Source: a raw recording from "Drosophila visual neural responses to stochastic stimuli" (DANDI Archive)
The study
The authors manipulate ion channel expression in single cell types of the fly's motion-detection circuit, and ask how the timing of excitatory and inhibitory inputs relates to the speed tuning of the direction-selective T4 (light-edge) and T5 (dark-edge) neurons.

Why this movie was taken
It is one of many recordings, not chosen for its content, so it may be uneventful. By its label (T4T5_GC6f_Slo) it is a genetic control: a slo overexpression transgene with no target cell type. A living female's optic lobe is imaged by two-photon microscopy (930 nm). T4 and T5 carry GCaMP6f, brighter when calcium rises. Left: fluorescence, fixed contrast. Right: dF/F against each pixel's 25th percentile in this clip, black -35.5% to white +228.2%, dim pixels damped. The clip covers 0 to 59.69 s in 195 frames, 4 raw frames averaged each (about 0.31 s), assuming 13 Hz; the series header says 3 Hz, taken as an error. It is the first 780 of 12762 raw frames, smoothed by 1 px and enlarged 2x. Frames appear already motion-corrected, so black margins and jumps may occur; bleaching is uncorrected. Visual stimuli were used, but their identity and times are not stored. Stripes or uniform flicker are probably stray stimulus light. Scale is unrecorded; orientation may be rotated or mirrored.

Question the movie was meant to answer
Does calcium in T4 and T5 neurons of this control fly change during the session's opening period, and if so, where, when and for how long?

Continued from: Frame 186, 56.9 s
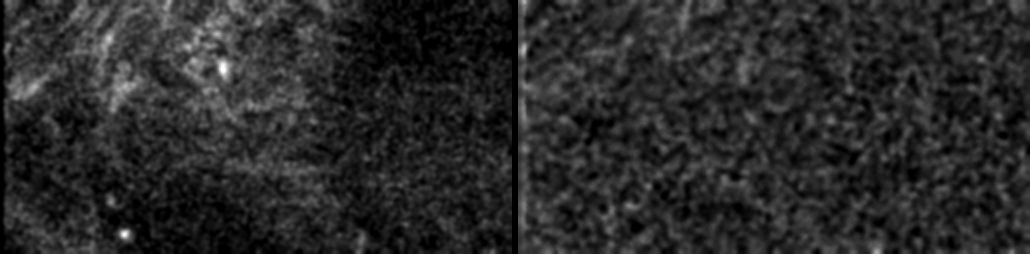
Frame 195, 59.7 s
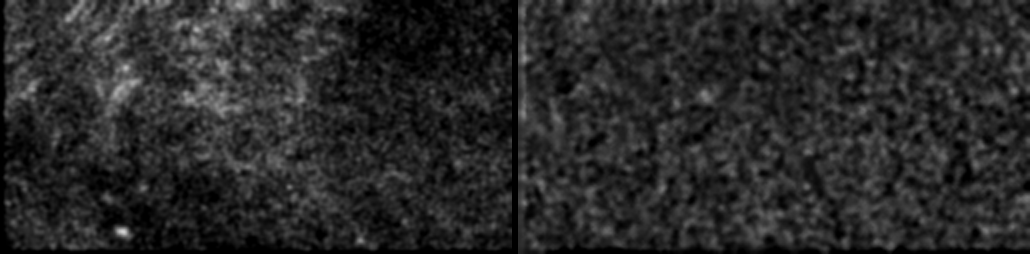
T4/T5 neurons stay mostly quiet to the end, and no travelling front crosses the far-side patch by 59.7 s. The previous fronts began at irregular intervals, so its absence in these three seconds says little about whether a stimulus recurs.

The one modest event is in the dense neuropil, at the edge of the site where the strand and loop were active. A few neighbouring processes show weakly raised calcium from about 56.9 s, and a bright, bouton-like swelling among them peaks at 57.8 s, then is near baseline by 58.8 s. That fits brief calcium entry and clearance in one or a few cells. The steady spot dims at 57.2 s and resting texture shifts, so focus movement may contribute.

Across this opening minute, the control fly's T4/T5 calcium changes are local and mostly brief, separated by lulls, with no sustained rise. Even-paced fronts in two opposite directions, with similar timing in other control flies of this dataset, make a visual stimulus the probable drive of the main episodes. Which stimulus it was, and whether the smaller events share it, remain unresolved.

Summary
T4 and T5 neurons compare differently delayed excitation and inhibition from neighbouring points in visual space, so that one direction of motion depolarises them best. GCaMP6f reports the calcium that follows. In this control fly, most of the labelled neuropil stayed near rest while small groups of processes became active briefly and in turn. Clusters were active at 0 s and, at the upper margin, at 1.2, 4.6 and 9.2-9.8 s. The clearest events were three travelling fronts along one axis: from the lower edge upward at 11.1-12.6 s, and in the opposite direction at 33.5-35.4 s (the strongest) and 45.8-47.1 s (weaker). Adjoining processes were recruited in order while those behind recovered. Between them came a neurite at 22.8-23.4 s with scattered sites that followed roughly upward, a strand and loop at 27.1-29.2 s that reactivated at 49.8-54.5 s, and wide activations at 31.7 and 56.0 s. Quiet spells lay at about 13-22 and 39-44 s. Brief calcium entry followed by clearance fits most events.

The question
Largely answered. Calcium changes locally and transiently, with no sustained rise across the neuropil. Most sites were active for under about a second; each front lasted about 1.5-2 s, and the longest linked bout almost 5 s (from 49.8 s). The best evidence is the orderly advance at 11.1-12.6, 33.5-35.1 and 45.8-47.1 s, at similar speeds, with little measured drift. Margin events (1.2, 32.0, 38.2 s) are less secure because movement could shape them. Stimulus times are not stored, but in two other slo control flies activity also travels in the same opening seconds, most clearly at 33.5-35.4 and 45.8-47.7 s, and a Mi1 control is most active in the same seconds, so a shared visual stimulus is the probable drive. This assumes that the recordings start at the same point of the protocol. The movie alone cannot separate T4 from T5 or test the slo transgene's effect.

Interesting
1. Fronts ran both ways along one axis at nearly the same speed (each crossing about 60% or more of the field's height in 1.2-1.5 s). An edge or bar swept across neighbouring receptive fields in opposite directions would do this. Confidence in the sequences is high, in the cause moderate to high. Stimulus records and receptive-field maps would test it; recording in darkness would reveal any spontaneous sequences.

2. Light outside the labelled neuropil rose around the fronts at 11.1 and 33.5 s, stayed raised through the lulls, and fell around 22-27 and 45-50 s. If this is stimulus light, the first two fronts followed light edges, so probably T4, and the front at 45.8 s a dark edge, so probably T5. Confidence is low to moderate. Separate light- and dark-edge trials, or labelling T4 alone, would test it.

3. The same processes were reused: the strand and loop at 27.1-29.2 and 49.8-54.5 s, a thin neurite at 22.8 and 47.1 s, and similar wide activations at 31.7 and 56.0 s, each pair about 23-24 s apart. A repeating stimulus block is plausible, but only one repeat of each is seen. The remaining 11,982 raw frames could be searched for the same order.

